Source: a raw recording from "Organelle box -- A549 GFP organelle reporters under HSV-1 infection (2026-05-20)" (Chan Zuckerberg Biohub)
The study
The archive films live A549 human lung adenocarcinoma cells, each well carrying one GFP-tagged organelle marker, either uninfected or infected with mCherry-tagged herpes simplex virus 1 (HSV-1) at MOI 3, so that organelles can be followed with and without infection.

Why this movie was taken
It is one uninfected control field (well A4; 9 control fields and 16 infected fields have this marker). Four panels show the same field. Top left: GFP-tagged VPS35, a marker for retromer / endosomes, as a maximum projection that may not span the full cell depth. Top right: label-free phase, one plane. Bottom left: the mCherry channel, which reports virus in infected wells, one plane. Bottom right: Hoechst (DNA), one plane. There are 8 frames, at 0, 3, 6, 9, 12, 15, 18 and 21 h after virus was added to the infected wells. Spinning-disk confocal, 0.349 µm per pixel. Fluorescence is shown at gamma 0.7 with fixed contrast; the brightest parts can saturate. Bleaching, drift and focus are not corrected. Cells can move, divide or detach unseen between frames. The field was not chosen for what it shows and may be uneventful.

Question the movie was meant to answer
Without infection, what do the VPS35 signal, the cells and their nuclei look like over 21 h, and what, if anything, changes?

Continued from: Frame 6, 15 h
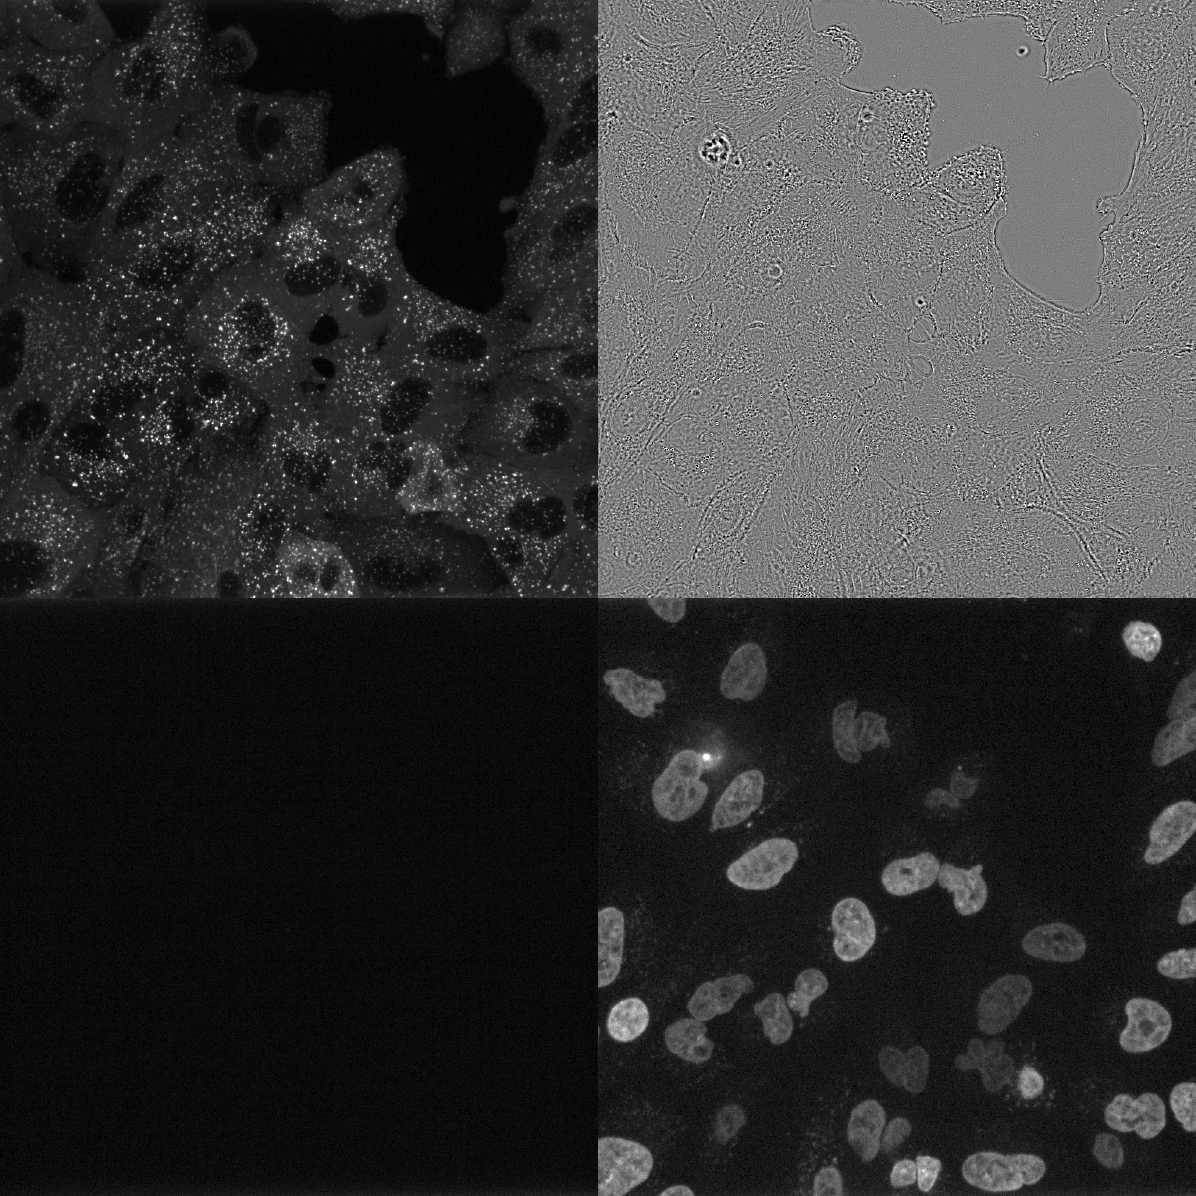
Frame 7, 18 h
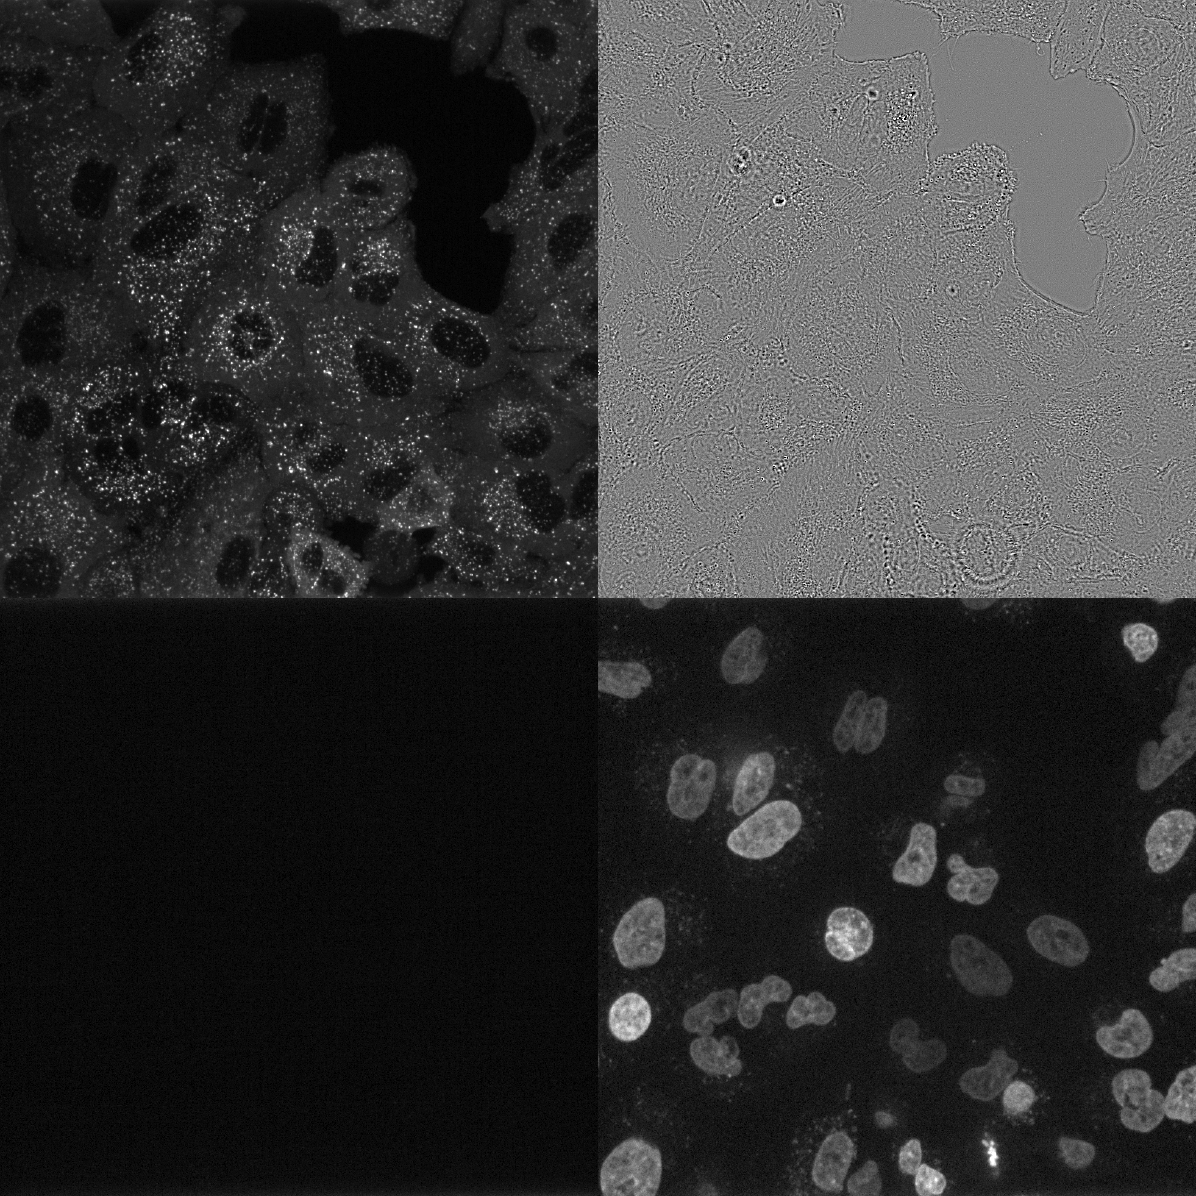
Proliferation continues, with another cell now in mitosis at the lower margin. A large bilobed nucleus there has become a dense, narrow chromatin bar inside a rounded cell, fitting a metaphase plate. Small gaps have opened around the cell, probably because it retracted as it rounded. Few VPS35 puncta are visible in it, unlike in the 9 h mitosis, but this cell was already poor in bright puncta at 12 and 15 h, with well under half the field's density. Its low signal therefore mostly predates mitosis, and retromer loss from endosomes cannot be inferred; the projection may also miss part of the taller cell. Near the field's centre, a nucleus has become rounder, brighter and coarser, possibly early prophase, with VPS35 endosomes encircling it.

The pair of nuclei near the free edge has smoothed and lies closely parallel with no visible cell boundary between them, making a binucleate cell plausible. Endosome-rich cytoplasm also surrounds the lower-left cluster of lobed nuclei, so multinucleation is possible there.

Neighbours have closed the two small holes, and the large gap narrows by about a sixth. The bright spot of apoptotic DNA is no longer visible, but vesicles persist in phase over a surviving nucleus, so a shift out of plane is as likely as clearance. mCherry remains dark.

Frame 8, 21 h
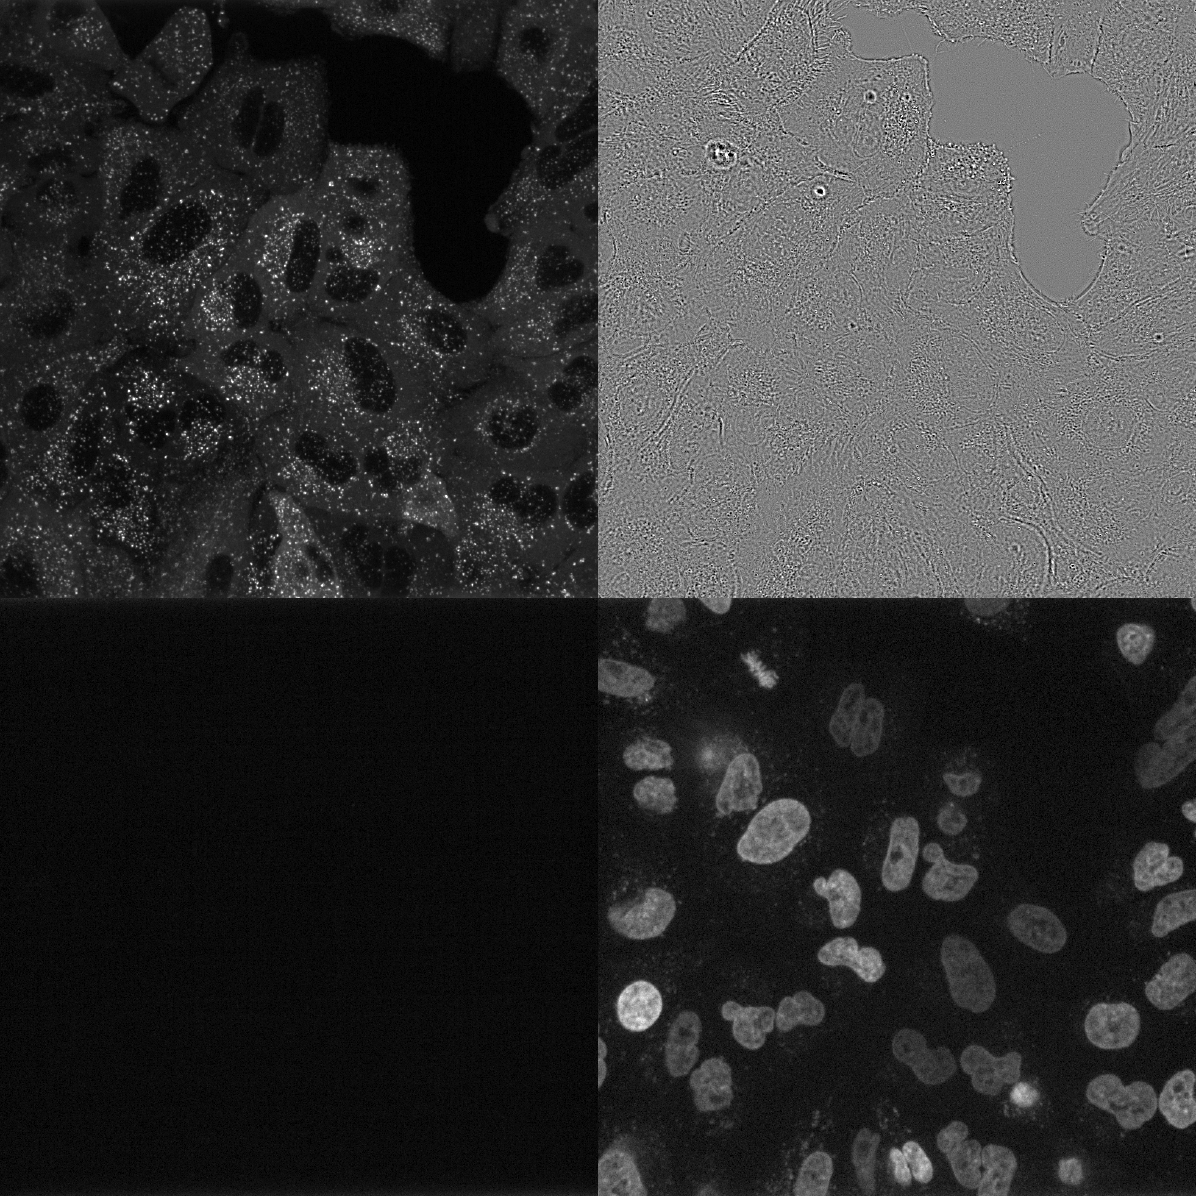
Proliferation now dominates: at least two mitoses have finished, probably a third, and another has begun. Two lobed nuclei replace the coarse central nucleus, supporting the prophase reading, and VPS35 endosomes cluster beside each. Two lobed nuclei likewise replace the metaphase plate at the lower margin, where respreading has closed the gaps and some brighter VPS35 puncta are visible again. By the apoptotic debris, a bilobed nucleus has become two separate, ragged ones, probably fresh daughters.

Near the upper margin, an interphase nucleus has condensed into a metaphase plate, and its cell has retracted, opening gaps from its neighbours. VPS35 puncta persist in it at about the field's density, though bright ones are fewer, so mitosis does not generally strip retromer from endosomes; the dimming could reflect dispersal or a taller cell that the projection samples incompletely.

The parallel nuclei still share one cytoplasm, strengthening the binucleate reading. The edge cell's two small DNA bodies have separated as it spreads, which argues against apoptosis. A blurred DNA glow beside the phase vesicles suggests that apoptotic debris remains out of plane.

Over 21 h the uninfected sheet rearranged and divided, while VPS35 stayed endosomal and mCherry dark.

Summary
VPS35 is a retromer core subunit that, from other work, is recruited to endosomes by Rab7a and SNX3 (PMC6031384) and helps sort receptors away from degradation. In this uninfected A549 sheet it stayed on discrete endosomes over a dimmer cytosolic pool and was largely excluded from nuclei from 0 to 21 h, while the cells around those endosomes changed a great deal.

From 0 to 9 h, cells mainly spread and migrated. They closed off the bay by 3 h and filled the resulting hole by 9 h, although brief new gaps also opened. Open substrate fell from about 34% to 11% of the field, with the largest gap still open at 21 h. One cell with clumped chromatin at 0 h probably died by apoptosis by 3 h, and its debris lingered.

From 9 h, division became conspicuous. Metaphase-like plates appeared at 9, 18 and 21 h, compact paired DNA at 12 h, and close-set daughter-like nuclei at 15 and 21 h. Mitotic cells rounded and retracted, then respread, with VPS35 puncta clustering beside many of the new nuclei.

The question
The movie answers most of the question. Without infection, VPS35 remains punctate and often clusters beside nuclei, with marked differences between cells but no sheet-wide redistribution. The contrast of puncta over cytosol held steady (about 2.0–2.1 throughout), whereas the same measure fell from 2.1 to about 1.4 in one infected field. Absolute VPS35 signal did drop, by about 29% in the cytosol and 12% in the puncta, mostly by 6–9 h; three other control fields of the well also dimmed. Bleaching, thinning as cells spread, or less protein could each contribute. Cells migrate, divide and fill gaps; separate nuclear profiles rise from 24 to 37, with touching nuclei counted once, and many are paired or lobed late on (12–21 h). One probable death occurs early (0–3 h). The mCherry channel stays dark in every frame.

True changes in VPS35 amount or endosome size remain unresolved, because bleaching and focus are uncorrected. Three-hour gaps hide most mitoses and cell lineages. The other control fields also fill gaps and divide, but they come from the same well and are not independent.

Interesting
1. *A probable binucleate cell.* Near the free edge, one nucleus at 12 h becomes a close pair at 15 h, which still shares one cytoplasm at 21 h, with no seam visible beyond the nuclei. A VPS35-bright pair at the lower margin may be another, though its two cells looked separate at 12 h. Cytokinesis may have failed, but closely apposed cells can pass for one binucleate cell (PMC11755469). Confidence is moderate; a membrane label and imaging every few minutes would test it.

2. *Lobed nuclei after division.* Several presumed daughters are lobed, and a dim pair at the lower centre stays so from 12 to 21 h. Lobed nuclei also occur at 0 h, here and in other control fields, so imaging need not be the cause. Uneven chromosome segregation or altered envelope reassembly could explain them, as could Hoechst or light stress; strong light delays chromosome alignment in other human cells (PMC10620154). The shape is clear, the cause uncertain. Lamin and histone labels, with Hoechst-free, low-light controls, would separate these.

3. *A small, persistently compact nucleus.* At the lower right, a small VPS35-rich cell keeps a bright, compact nucleus (roughly 60–100 µm²) from 0 to 21 h without visible division or fragmentation. It may be quiescent, stressed or perched on neighbours. Its identity across frames is likely, its state unknown. Z-stacks with cell-cycle and caspase reporters would help.

